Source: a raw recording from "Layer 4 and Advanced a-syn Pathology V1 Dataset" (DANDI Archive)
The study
Alpha-synuclein preformed fibrils, which seed Lewy-like aggregates, were injected into mouse primary visual cortex (V1). Neuronal calcium was then imaged there in vivo: layer 4 at 3-6 months after injection, and another mouse line at an advanced stage of pathology.

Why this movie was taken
It is one of many runs collected to follow V1 activity, and was not chosen for what it shows. Live Scnn1a-Cre:GCaMP8s mouse 1805, 3 months after injection, 300 um deep; whether it received fibrils or was a control is not stated. Two-photon imaging of GCaMP8s, targeted mainly to layer 4 excitatory neurons; it brightens when they fire and does not label aggregates. Left: fluorescence, fixed contrast. Right: same field, dF/F above each pixel's 30th percentile in this clip, 0% (black) to +120% (white); fine speckle is noise, embossed edges are tissue motion. The run is labelled DG, read as drifting gratings; stimulus times are not stored. The clip covers 0-59.6 s (150 frames, about 0.4 s apart), an excerpt of raw frames 629-1228 of 1500, 4 averaged per frame, rigidly aligned and smoothed. Brief events are blurred, and bleaching is uncorrected. Scale not recorded; the view may be rotated or mirrored.

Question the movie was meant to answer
Which cells in this field change in calcium during the visual stimulation run, when, and are any changes shared between cells?

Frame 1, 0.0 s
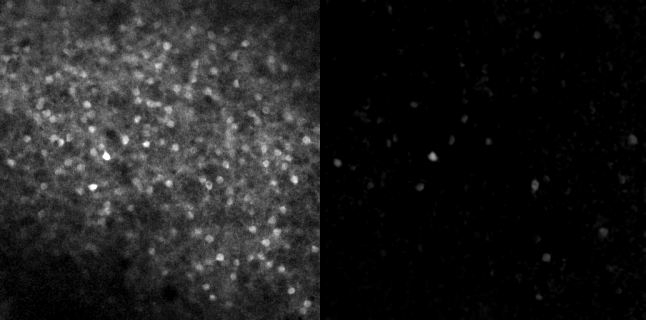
Excitatory neurons of layer 4, the main thalamic input layer of mouse V1, fill this field as small, densely packed somata amid a diffuse glow of labelled dendrites and axons. In such cells, spikes driven by visual input open voltage-gated calcium channels; calcium binds GCaMP8s, which brightens within tens of milliseconds and fades over a fraction of a second or longer, so a sustained signal implies repeated firing. Neurons in mouse V1 generally prefer particular grating orientations or directions, with differently tuned cells intermixed, so each grating should recruit a scattered subset. Fibril-seeded pathology could alter that recruitment, but aggregates are unlabelled and this animal's treatment is unstated.

At the start the population is sparsely active. Most somata sit near their own baseline, while one strongly bright neuron is also clearly elevated in dF/F, and perhaps a dozen others, scattered among quiet neighbours, are modestly raised. Another neuron that is nearly as bright in raw fluorescence shows only a small rise, so brightness alone may reflect indicator level or persistently high calcium. The excerpt begins mid-run, so these elevations may be decaying from earlier firing, evoked or spontaneous. The round dark gaps are probably vessels or unlabelled cells.

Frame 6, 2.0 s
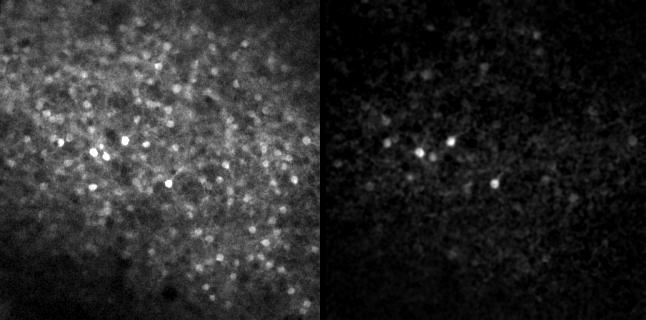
A small new group of neurons joins the first active one, its members starting one after another rather than together. The first bright neuron keeps nearly all of its signal over these 2 s, so it is probably still firing. Most of the weakly raised cells fall toward baseline, as expected if their calcium was left over from previous spiking. A neighbour is already rising by 0.4 s, is near its peak by 0.8-1.2 s and stays high, so it is probably still firing. Another cell in the same cluster climbs more modestly to about 1.6 s. A more distant neuron rises from 1.2 s, along with a thin process leaving its soma, probably a proximal dendrite filling with calcium as spikes back-propagate. The last, beside the first neuron, is faintly raised at 1.2 s and climbs steeply to 2.0 s.

The neuropil also brightens weakly, in single 0.4 s steps at 0.4 and 2.0 s. The active periods overlap while most neighbours stay quiet. One grating could recruit similarly tuned cells with different delays or phase preferences, but spontaneous firing would fit too.

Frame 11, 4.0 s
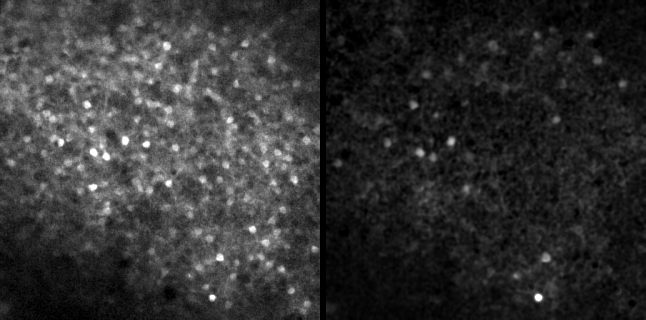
Activity is turning over to a new set of neurons, and by the end a weak calcium rise is also spreading through the neuropil. The active neuron outside the earlier cluster loses about half of its signal by 2.8 s and is only weakly raised by 4.0 s, as expected if its firing slowed and stopped after 2 s. The two brightest cluster cells fall more slowly and remain raised, so they are probably still spiking at a lower rate.

Far from them, one neuron climbs weakly from about 2.8 s, then jumps between 3.2 and 3.6 s to become the strongest responder, which suggests a burst. A nearby neuron rises more modestly, and by 3.6 s about two dozen scattered somata are at least weakly raised.

From 3.6 s, the diffuse dF/F between somata increases over much of the field. Shared input to dendrites and axons, from a new grating or a change in arousal, could produce this. The tissue slid briefly sideways at 2.4 s, so the animal may have moved then, but it was steady through the rise at 3.6-4.0 s.

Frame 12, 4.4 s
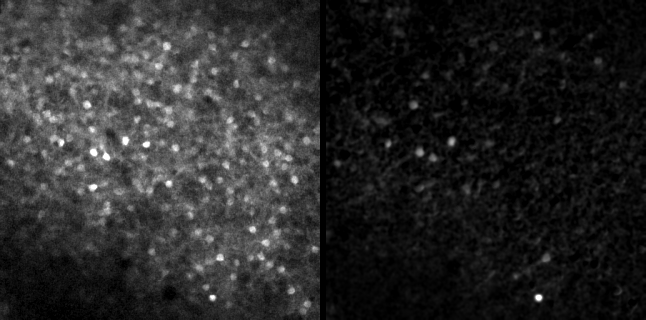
The shared rise does not last: by 4.4 s the diffuse neuropil dF/F has dropped across most of the field, while the strongest responder stays bright and the cluster neurons keep most of their signal. Those cells are probably still firing or only slowly clearing calcium. The responder's modestly active neighbour dims, as do several scattered cells that had joined by 3.6 s.

A brief volley of shared input that ended could lower neuropil calcium this way, since signals in thin dendrites and axons can clear quickly. The fall is about 8% and fairly even over the field. The dF/F texture looks streaked, but the tissue does not measurably shift and the pattern of quiet somata is unchanged, so a focus shift is an unlikely cause. A general brightness change of the image is harder to exclude, because neuropil and quiet somata both dim.

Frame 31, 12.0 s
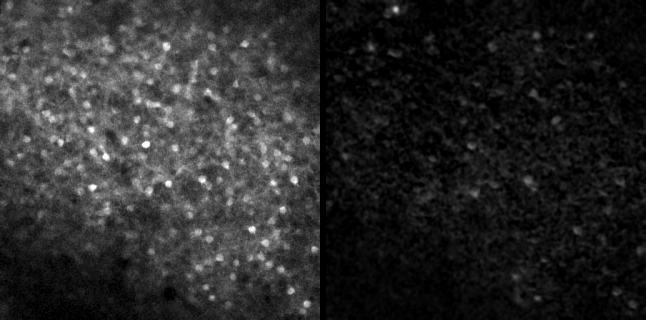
Firing in the earlier group winds down while other neurons take over, some singly and some in brief local sets. The strong responder loses about half its signal by 5.6 s but remains raised to 8.0 s, and the cluster cells fade unevenly, until little is left by 12.0 s. GCaMP8s normally clears faster than this, so their firing probably tapered off rather than stopping at once.

One neuron near the middle of the field is active at 5.6 s but gone by 6.8 s, suggesting a short burst. Another appears at 6.4 s, is strongest at 7.6 s, dips at 9.2 s and recovers by 10.0 s, so it probably fired again. Near the edge of the field, a third is raised at 8.0 s and is the strongest cell at 12.0 s.

Three weak neuropil rises are local. One at 6.4 s favours one side of the field, one at 7.6 s the other side, with about eighteen somata raised, and one at 9.2 s a third part with a few neurons. The tissue is steady at each, so shared local input is plausible; a broader rise at 11.6-12.0 s recruits few somata. No response spans the population, and grating-driven firing cannot be separated from spontaneous firing.

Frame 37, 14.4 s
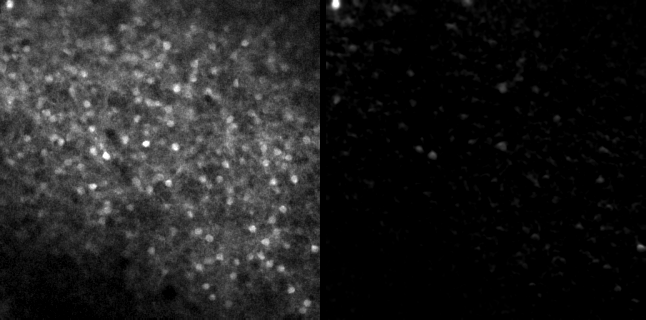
Firing passes to another few scattered neurons, while the weak, widespread signal present at 12.0 s subsides. The strongest cell at 12.0 s, near the edge of the field, loses about half its signal by 13.2 s and is only weakly raised at 14.4 s. This is slower than GCaMP8s decay alone, so its spiking probably tapered. A neuron in the nearby corner of the field then climbs steadily from 13.2 s to become the strongest by 14.4 s. This ramp over several frames suggests repeated spikes adding calcium faster than it clears.

Two adjacent neurons left of the field's middle are raised together from about 13.6 s, one clearly stronger. They are the first bright neuron and the neighbour that joined it by 2.0 s, so their pairing recurs. Another neuron builds from 13.2 s to a peak at 14.0 s, and one more appears only at 14.4 s. Shared input could recruit the adjacent pair, but two episodes cannot show consistent co-tuning.

Neuropil dF/F is mostly low by 13.6 s, without a matching loss of the new somatic signals. The tissue stays steady until a small sideways shift at 14.4 s, so this decline is probably not a focus change.

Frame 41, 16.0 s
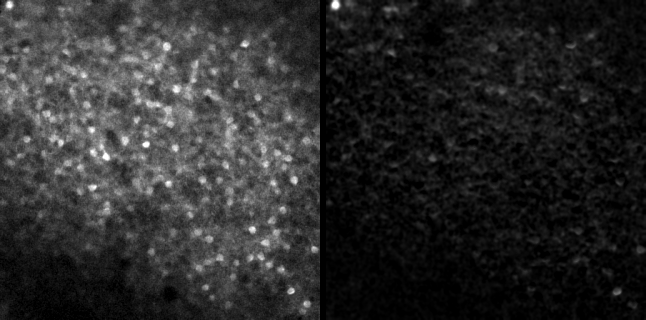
A weak calcium rise spreads through the neuropil at 16.0 s after a mostly quiet second, and few somata join it strongly. The diffuse signal appears within one 0.4 s step across most of the labelled tissue, about 13% in raw fluorescence and strongest in one half of the field. Shared input to dendrites and axons would fit; in layer 2/3 of mouse V1, neuropil responds to gratings and fluctuates coherently over at least 200 um (PMC5519560). Earlier rises came near 4.0, 6.4, 7.6, 9.2 and 12.0 s, so they follow no clear rhythm. Crescent-shaped edges appear, but the tissue does not shift and the pattern of quiet somata is unchanged, so a focus shift is unlikely.

Before this, the corner neuron stays strongly raised, probably by continued spiking. One of the adjacent pair fades by 14.8 s while its stronger partner persists, so they were not tightly locked. An upper-middle neuron is clearest at 14.8-15.2 s, then weakens. At 15.2 s several neighbours in the opposite corner rise together over a locally raised neuropil, and most fade by 16.0 s. Shared local input could do this. A neuron beside them brightens at 16.0 s.

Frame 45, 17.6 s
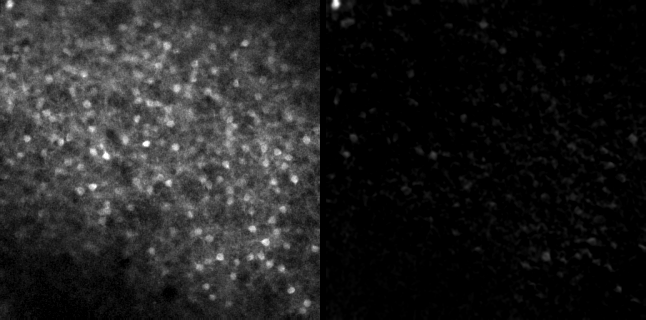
The shared neuropil signal drains away over about 1.6 s, while the corner neuron stays strongly raised, as it has since about 14.4 s. GCaMP8s would normally have faded by now, so that neuron is probably still firing. The diffuse dF/F falls in uneven steps and is lowest at 17.6 s, with the remnant mostly in the half of the field away from the corner neuron. The crescent edges are mostly gone by 16.4 s, before the diffuse signal has cleared, which slightly favours a real calcium component at 16.0 s. An uneven focus shift could still shape this regional fade.

Somatic firing stays sparse and weak. The neuron near the opposite corner, bright at 16.0 s, declines gradually, as expected when spiking stops or slows. Near the middle, one neuron is weakly raised from 16.4 to 17.2 s and gone by 17.6 s, probably after a few spikes. The volley thus recruited no lasting group of cells.

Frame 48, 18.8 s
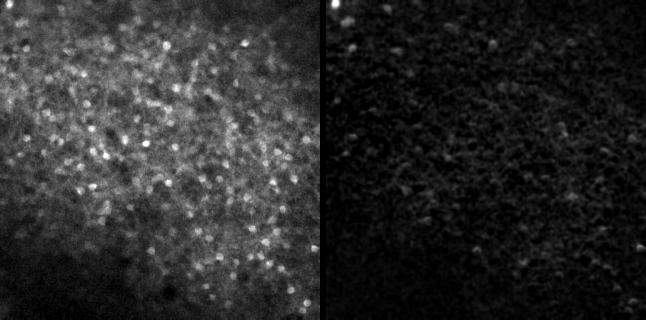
The layer 4 field falls almost silent at 18.0 s, then a weak, shared calcium rise returns to the neuropil by 18.8 s. The low point is an even dimming of about 8% across the field within one step, so a general brightness change could exaggerate it; even the corner neuron dips slightly, though it is nearly the only cell clearly raised. It stays bright overall, now for over 4 s, which supports ongoing firing. A close neighbour strengthens by 18.4 s, as does a neuron at the far edge of the field. Both remain raised at 18.8 s, when two more neurons near the corner start to rise. Another cell in the far half appears at 18.4 s but quickly weakens, so these cells do not share one time course.

The diffuse rise appears mainly in the last 0.4 s step, with few somata joining strongly. Shared synaptic input or an arousal change could produce it. The tissue is steady and the pattern of quiet somata is unchanged across this step, so a focus shift is not needed to explain it.

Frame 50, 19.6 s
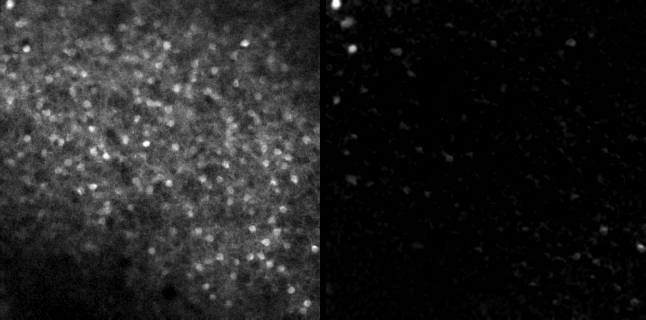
The brief shared rise collapses while a small group of neurons near the corner strengthens, so somatic firing and the diffuse neuropil signal come apart. Neuropil dF/F falls sharply by 19.2 s and is nearly gone by 19.6 s, faster than the 1.6 s fade after 16.0 s. GCaMP8s could clear a brief volley in thin processes this quickly. The tissue stays steady, so a reversing focus shift is less likely.

The corner neuron stays bright for a fifth second, and its closest neighbour remains raised. A second nearby neuron, already rising at 18.8 s, roughly doubles by 19.2 s and holds, brightening in raw fluorescence too, which suggests a burst or renewed firing. A third, farther along the same side, rises in the same two steps, more weakly, and is slightly lower at 19.6 s. The neuron at the far edge of the field stays raised, and one distant cell becomes modestly active. The second and third neurons thus start together within the 0.4 s sampling, on the shared neuropil rise, so common local input could link them, although the corner neuron began several seconds earlier.

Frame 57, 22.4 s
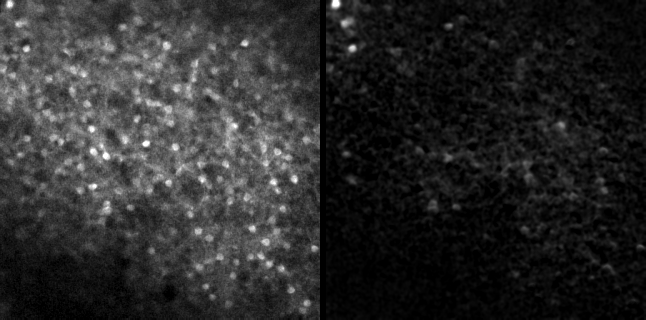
The layer 4 population stays nearly silent for about 2 s, apart from a faint diffuse rise at 21.2 s, then calcium rises abruptly across the neuropil at 22.4 s. The diffuse dF/F appears within one 0.4 s step, about 10% in raw fluorescence and strongest through the middle of the field. Thin branching processes stand out within it, and a few scattered somata rise too, including one that also brightens in raw fluorescence. A volley of shared input reaching dendrites and axons, with spikes in only a few cells, would fit. The tissue is steady and the pattern of quiet somata is unchanged across this step, so a focus shift is an unlikely cause, and the patchy, process-like pattern favours real calcium.

The corner neuron remains bright about 8 s after its rise, probably through continued firing. The second nearby neuron also persists, and the closest neighbour strengthens from 21.6 s, while the third fades by about 20.4 s. The neuron at the far edge of the field declines gradually, and a cell along that side is active only around 20.4-20.8 s. This group therefore shares a location but not a time course.

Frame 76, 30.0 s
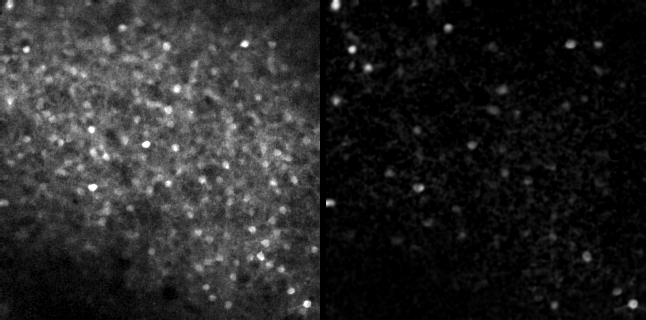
Layer 4 shifts from near silence to sustained, scattered recruitment, with about two dozen somata raised by 30.0 s over a quiet neuropil. The diffuse signal of 22.4 s is gone by 23.6 s, and only a dozen or so somata are raised at 24.8 s. A neuropil rise then builds from 25.6 s, covers the field at 26.4 s and has mostly subsided by 27.6 s, leaving about twenty somata still raised. Another flashes at 29.2 s and is gone by 29.6 s. The tissue slides slightly sideways around 25.6-27 s and again at 29.2 s, which accounts for the crescent edges and streaks and may shape weak signals.

An upper-middle neuron and one at the far edge of the field light up at 26.4 s. The first brightens in raw fluorescence too, weakens by 28.8 s and partly recovers by 30.0 s, so it probably fired again; the second decays over about 3 s. A mid-field neuron builds by 27.6 s and an adjacent pair near the opposite margin by 26.8 s; all stay raised, suggesting repeated firing. Others join by 30.0 s, possibly through a grating or arousal. The corner neuron and its second neighbour remain bright, the former for over 15 s.

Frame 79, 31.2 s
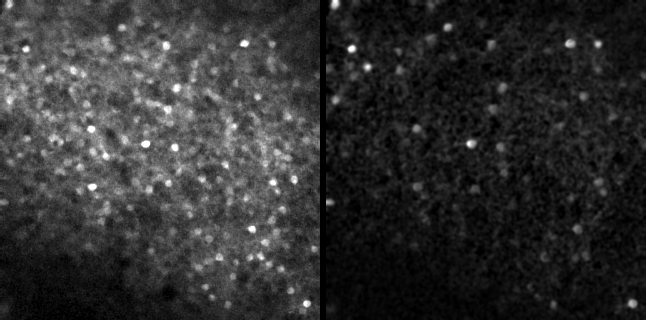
Layer 4 keeps its scattered firing going as a weak calcium rise builds through the neuropil. This diffuse dF/F grows over about 1.2 s, from near nothing at 30.0 s, more gradually than the earlier one-step rises. Sustained synaptic drive or a slow arousal change could accumulate this way, although several somata dim or sharpen in raw fluorescence, so slow focus drift may add to it.

The active set also turns over. A mid-field neuron holds a modest level until 30.8 s, then jumps at 31.2 s, suggesting a new burst. Its neighbour emerges from 30.4 s and brightens in raw fluorescence too, so it probably began firing. Another cell strengthens by 30.8 s, and two close neighbours appear only at 31.2 s. Meanwhile several cells active at 30.0 s fade. The corner neuron and its nearest neighbours stay bright, as does the adjacent pair near the margin. These staggered onsets make the recruitment look like overlapping responses, not one synchronous event.

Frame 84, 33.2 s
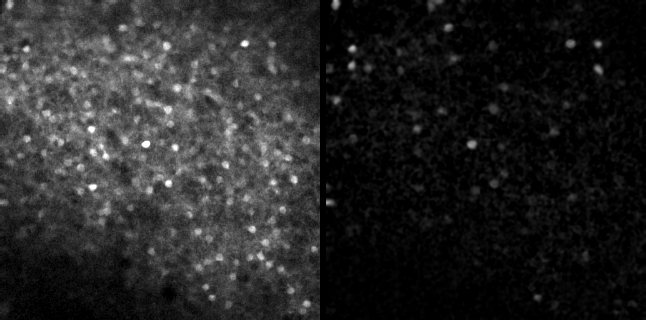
Layer 4 firing peaks around 32.0 s, with about three dozen somata raised, then contracts to half that number as the shared neuropil signal disappears, leaving the field mostly quiet by 33.2 s. The mid-field neuron that jumped at 31.2 s declines but stays raised, so its spiking probably tapered rather than stopped, while its neighbour is nearly gone by 32.8 s. Several cells in the corner opposite the persistently active group also fade, the brightest within about a second.

Two local changes run against this decline. A third neuron beside the adjacent pair near the margin builds from about 32.0 s and is strong by 32.8 s, as the pair begins to weaken, so it probably started its own firing. Near the persistently bright corner cells, one neuron fades while another close by strengthens at 33.2 s.

The streaks and crescent edges from 31.6 to 32.8 s come from small sideways shifts of the tissue, less than a soma across, which may distort the weakest signals but leave the pattern of somata intact.

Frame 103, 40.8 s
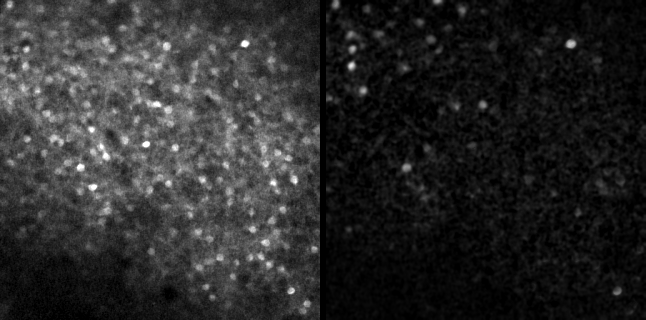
Layer 4 keeps a few neurons active for many seconds while brief local volleys pass through different parts of the field. Near the corner, the second neighbour and the cell that strengthened at 33.2 s remain bright throughout, but the corner neuron itself fades to near baseline by 36.4 s, so its long firing finally tapered. One member of the marginal pair also stays bright, strongest near 39.2 s, while its partner and the third neuron beside them fade, so these three cells clearly differ in timing. The mid-field neuron persists to about 37.2 s, then dwindles, suggesting slowing spikes.

At 35.2-35.6 s, a cluster in the opposite corner, its brightest neighbour and a more distant cell rise over locally raised neuropil; most are weak or gone by 36.8 s. At 37.2 s the neuropil around the corner group rises by about 15% while the far side stays near baseline. In that step the corner neuron jumps back and a close neighbour goes from weak to bright. The tissue is steady, so a local volley of shared input is likely; the diffuse signal largely clears by 37.6 s, but both neurons stay raised, probably firing on.

Two adjacent neurons nearer the middle rise by 38.8 s, one more strongly, while another builds unevenly from 37.2 to 40.8 s.

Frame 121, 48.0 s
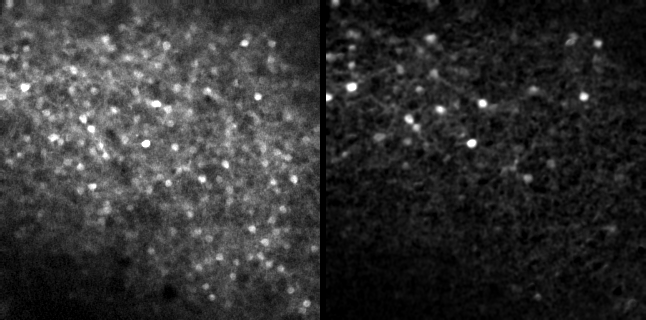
Layer 4 goes through two broad recruitments, each of about forty somata and most of them in the quarter of the field around the corner group. A local neuropil volley covers that quarter at 41.2 s while the far side stays quiet. Near its border one neuron peaks at 42.0-42.8 s with fine processes radiating from its soma, probably dendrites filled by back-propagating spikes, then fades over several seconds. Somatic activity widens to about 42 cells at 43.2 s and falls by more than half by 45.6 s. The brightest cell at 40.8 s, near the margin, dims after 43.2 s while its close neighbour strengthens by 45.6 s.

The second recruitment builds from 46.4 s. A mid-field neuron leads: it is weak at 46.0 s and very bright from 46.4 s. Several others jump by 48.0 s, including an adjacent pair, brightening in raw fluorescence as well, and thin processes stand out. Firing is therefore the likely cause.

Several of these cells were already raised at 43.2 s, and one, on the far side of the field, returned to near baseline between. The partly overlapping sets suggest recurring shared drive, perhaps from a preferred grating, but two episodes cannot establish co-tuning. The embossed texture at 44.4 s is a small sideways shift.

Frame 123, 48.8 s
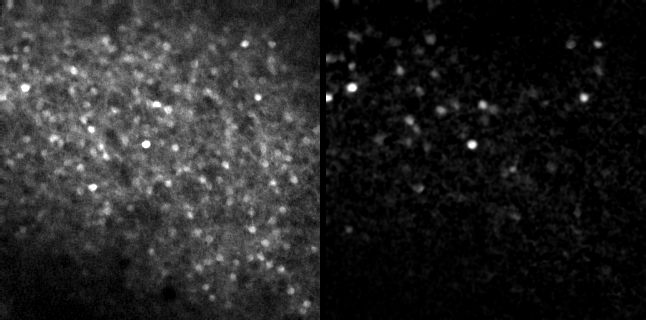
The recruitment at 48.0 s breaks up at once: most of the newly raised neurons start losing calcium, while a few stay strong. The adjacent pair and two nearby cells dim stepwise through 48.4 and 48.8 s but remain above baseline. This gradual loss fits spiking that stopped or slowed, leaving GCaMP8s to decay. The leading mid-field neuron and a bright cell near the field's margin barely change, so they are probably still firing, although the display ceiling could hide a modest fall.

The shared input, if real, was brief: the thin processes seen at 48.0 s are mostly lost by 48.4 s, and neuropil dF/F is nearly gone by 48.8 s. Embossed texture at 48.4 s and uneven dimming of somata in raw fluorescence suggest a focus shift, which could exaggerate both fades.

A close neighbour of one fading cell is weakly raised from 48.4 s, perhaps after a few spikes. The cells thus overlapped in activity but did not share one duration.

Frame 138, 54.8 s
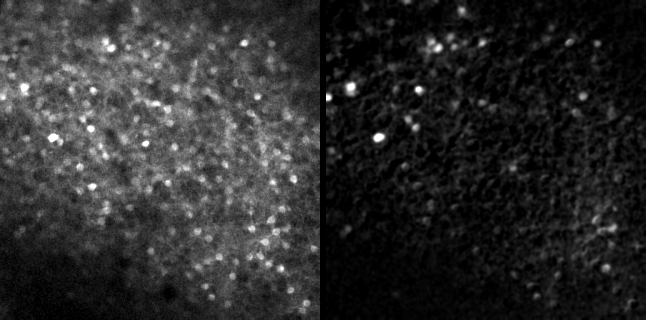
Layer 4 hands activity from the fading recruitment to a new set of neurons that build over several seconds. The leading mid-field neuron stays bright to 50.8 s, then dims progressively and is nearly at baseline by 54.8 s. This is slower than GCaMP8s decay alone, so its spiking probably tapered off. The adjacent pair behaves differently: its stronger member fades by 49.2 s, rises again to its earlier peak at 50.8 s and stays raised, while its partner falls close to baseline and returns only by 54.4 s, so each probably fired again at its own time. The bright cell near the margin remains raised throughout, and a touching neighbour joins it by 53.6 s.

A neuron near that margin climbs in two steps, at 50.4 and 53.6 s, to very bright at 54.8 s, as repeated or accelerating firing would produce. Separately, a compact upper cluster emerges at 50.8 s and peaks around 53-54 s over locally raised neuropil, consistent with shared local input. Another neuron strengthens from 53.2 s. At 54.8 s several cells rise over locally brighter neuropil in the opposite corner. Streaks and embossing from 52.4 s come from small sideways shifts, so the weakest changes are uncertain.

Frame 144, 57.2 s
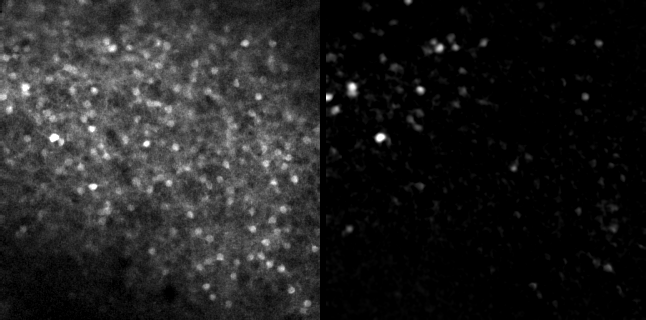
Layer 4 keeps a small group of neurons active while weaker responses elsewhere decline, with the number of raised somata falling by about half from its level at 55.2 s. The two brightest cells near the margin stay strongly raised throughout, probably through continued firing, although the display ceiling could hide changes. Close to them, another neuron emerges at 55.2-55.6 s and persists to 57.2 s, brightening in raw fluorescence too, so it likely began spiking while its neighbours were already active. The upper cluster remains modestly raised, suggesting prolonged rather than single-burst activity.

On the far side, a modestly active neuron shows fine processes radiating from its soma, clearest at 55.6 s. These are probably dendrites carrying calcium from back-propagating spikes; they fade while the soma stays weakly raised. Several cells in the corner beyond it weaken unevenly.

At 57.2 s, neuropil dF/F drops across the field within one step, evenly and by about 10% in raw fluorescence. The tissue slides slightly sideways, but the pattern of somata is intact once that is allowed for, and quiet somata keep their brightness above the surrounding neuropil. This favours a real loss of diffuse signal over defocus, perhaps shared input ending.

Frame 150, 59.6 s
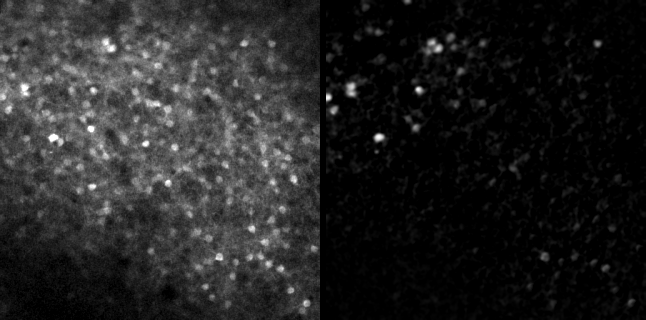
Layer 4 ends the excerpt with one regional group of neurons still active while most of the field is quiet. The brightest cell near the margin stays strongly raised, so it is probably still firing. In the touching pair close by, the brighter member dims around 58.0 s to match its partner, consistent with slower spiking. In the upper cluster, several dimmer members nearly disappear as the whole field darkens at 57.6 s and return together by 58.4 s. Most only regain their earlier level, but one ends brighter than before the dip, which suggests some added firing within a shared active period.

In the opposite corner, one neuron is weakly raised by 58.8 s, and another appears at 59.6 s, while a few weak cells elsewhere fade.

Neuropil dF/F is lowest at 57.6 s, then partly returns around the active group by 58.4 s. Local input could explain this, although the even darkening at 57.6 s also touches the somata. The faint field-wide texture at 59.6 s may be noise.

Across the clip, changes are shared mostly in brief, partly overlapping sets, and without stimulus times none can be assigned to a grating.

